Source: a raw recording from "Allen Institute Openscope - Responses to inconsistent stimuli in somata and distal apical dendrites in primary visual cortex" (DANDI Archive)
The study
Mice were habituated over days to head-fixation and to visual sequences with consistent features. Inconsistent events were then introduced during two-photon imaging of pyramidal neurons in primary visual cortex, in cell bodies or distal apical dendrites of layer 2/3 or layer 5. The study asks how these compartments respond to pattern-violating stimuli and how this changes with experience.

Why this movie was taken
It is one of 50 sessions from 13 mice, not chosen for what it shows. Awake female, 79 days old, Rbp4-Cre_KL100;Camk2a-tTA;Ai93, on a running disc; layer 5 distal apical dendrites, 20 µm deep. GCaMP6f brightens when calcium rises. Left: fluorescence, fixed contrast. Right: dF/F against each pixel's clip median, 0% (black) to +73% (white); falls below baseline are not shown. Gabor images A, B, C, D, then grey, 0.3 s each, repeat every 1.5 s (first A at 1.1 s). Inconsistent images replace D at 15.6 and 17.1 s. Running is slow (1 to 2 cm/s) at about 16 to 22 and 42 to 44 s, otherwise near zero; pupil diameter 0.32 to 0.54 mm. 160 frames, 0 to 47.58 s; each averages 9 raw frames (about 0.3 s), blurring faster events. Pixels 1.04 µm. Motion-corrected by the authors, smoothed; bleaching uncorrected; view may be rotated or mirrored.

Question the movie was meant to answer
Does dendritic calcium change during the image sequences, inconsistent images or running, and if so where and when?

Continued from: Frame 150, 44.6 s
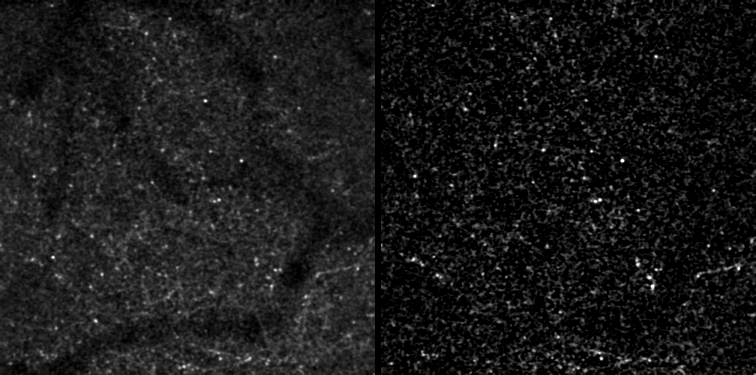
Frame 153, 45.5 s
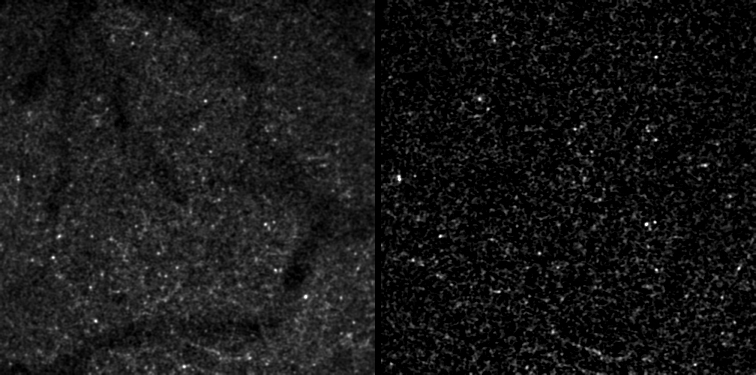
The tuft branches that brightened at 44.6 s lose their calcium signal after running ends, at different rates. By 44.9 s the long thin process beside the oval gap is reduced to dots near the field edge, and the beaded cluster is weaker, both keeping roughly 40 to 60% of their peak. Such a fall is well within GCaMP6f decay, whose half-time is near 140 ms in transgenic neurons of this area (PMC4177405), so a brief spike or burst remains the simplest reading. The central pair fades more gradually, still bright at 44.9 s and only a trace by 45.5 s, which fits a longer or repeated local load.

Meanwhile the scattered set fires again. The pair above the gap, the spot at the opposite edge and short segments elsewhere rise together from 44.9 to 45.5 s, as they did at 22.4 s, so they probably share a neuron or a strong common input rather than receiving separate local inputs.

No new branch lights up along its length as A, B and C pass. Diffuse fluorescence of the layer stays about 10% above rest while the pupil remains wide (0.54 mm) and running is near zero, so this signal follows arousal more closely than running.

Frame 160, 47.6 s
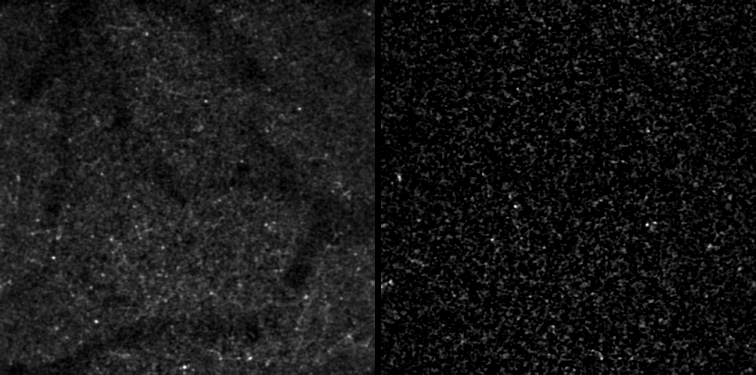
Several tuft branches load with calcium together, after recorded running has ended, and are quiet again within about 0.6 s. At 46.1 s a thick branch at the field edge below the oval gap, different from the edge branch of 16.8 s, becomes very bright, along with a beaded segment between them, a spot beside the gap and short pieces elsewhere. Most were inconspicuous at 45.8 s, and by 46.7 s nearly all are near background. The strong, elongated edge signal fits a dendritic spike or back-propagating burst, falling at the pace of GCaMP6f decay.

The scattered set, active since 44.9 s, peaks in the same frame. Its pair above the gap, opposite-edge spot and short segments are quiet at 46.7 to 47.0 s, fire together again at 47.3 s and mostly fade by 47.6 s. Such joint switching at distant sites, with nothing else dimming, points to one neuron's tuft or tightly coupled neurons rather than a change of focus.

The burst falls near grey-to-A, but the next such transition, at 47.6 s, finds the tufts nearly silent. Across the clip, branch events are sparse and brief, without reliable image locking, and running is neither sufficient nor required. The layer-wide signal behaves differently: it follows the image sequence faintly, about 2% higher around C than D, and rises 7 to 15% in the aroused periods.

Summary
Layer 5 pyramidal neurons extend apical tufts into layer 1, where calcium can rise through local synaptic input, dendritic spikes or back-propagating somatic spikes. GCaMP6f reports these rises wherever a branch crosses the plane. For most of the clip individual branches were quiet, and activity came as brief events in a few recurring groups of sites.

A scattered set of at least 15 small sites, including the recurring spot above the oval gap, fired together in about a dozen bursts (for example 3.3, 6.0, 22.4, 45.5 and 47.3 s). A forked branch and its second site were active at 17.1 to 17.7, 20.0 to 20.6, 30.5 to 30.8, 41.3 to 42.2 and 43.1 to 43.4 s. Other branches fired rarely: one edge branch (0.0 and 16.8 s), two clusters (19.5 to 19.8 s and 20.3 to 20.6 s) and another edge branch with several pieces (46.1 s). Events usually lasted under a second and fell at a pace that GCaMP6f decay allows (PMC4177405). Vessels and constant bright points stayed in place, so depth movement explains little, though small shifts cannot be excluded.

Beneath these events, the diffuse fluorescence of the whole layer rose by 7 to 15% from about 16.5 to 21.2, 29.6 to 32.6 and 42.2 to 47.6 s.

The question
Largely answered for the image sequence and arousal, not for violations. The layer as a whole follows the sequence weakly: fluorescence was about 2% higher around C than around D in 29 of 31 cycles, over the whole field. Individual branches and groups were not reliably locked to any image (46.1 versus 47.6 s).

The first inconsistent image brought no prompt widespread response (15.9 s), and the layer-wide swing around both inconsistent images was within its usual range. The fork rose around the second (17.1 to 17.4 s), but rose as strongly at 41.6 s without one.

The diffuse rise tracks arousal: averaged in 2 s bins it correlates with pupil diameter (r about 0.83). It accompanied both running bouts, occurred without recorded running at 29.6 to 32.6 s, and outlasted running at 44 to 47.6 s while the pupil stayed wide. Branch events were commonest in the first running bout, yet several came without running. In other work, both visual stimulation and locomotion raise tuft calcium in these neurons (PMC6974354). Two inconsistent images overlapping one running onset cannot separate violation from arousal.

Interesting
First, the scattered set spans about 350 µm yet its sites rise and fall together (typical pairwise correlation about 0.7), and nothing dims when it fires. It is probably one neuron's tuft meeting the plane at many points, since tuft signals in this area are mostly tuft-wide (PMC6974354), or tightly coupled neurons; axonal varicosities of one cell would look similar. I am fairly confident of the shared source, less of its identity. Sparse labelling with volumetric tracing and simultaneous somatic imaging would decide.

Second, the forked branch and its second site were active together in five episodes (correlation 0.94) but independently of the scattered set (0.06). At 20.3 s both groups and a third were active at once, though the fork had started earlier. Separate neurons thus seem to be recruited together in an aroused state. Imaging somata and tufts of several labelled neurons across many running bouts would test this.

Third, the layer-wide signal follows the Gabor sequence although no single branch does. A similar lock appeared in two of three other Gabor sessions examined, peaking at different images, and was absent from a session of moving squares. It probably pools weak responses of many layer 5 processes. It was smaller inside vessels, which argues against stray screen light, but a dark-shutter control and more cycles with inconsistent images are needed to show whether it carries prediction error.

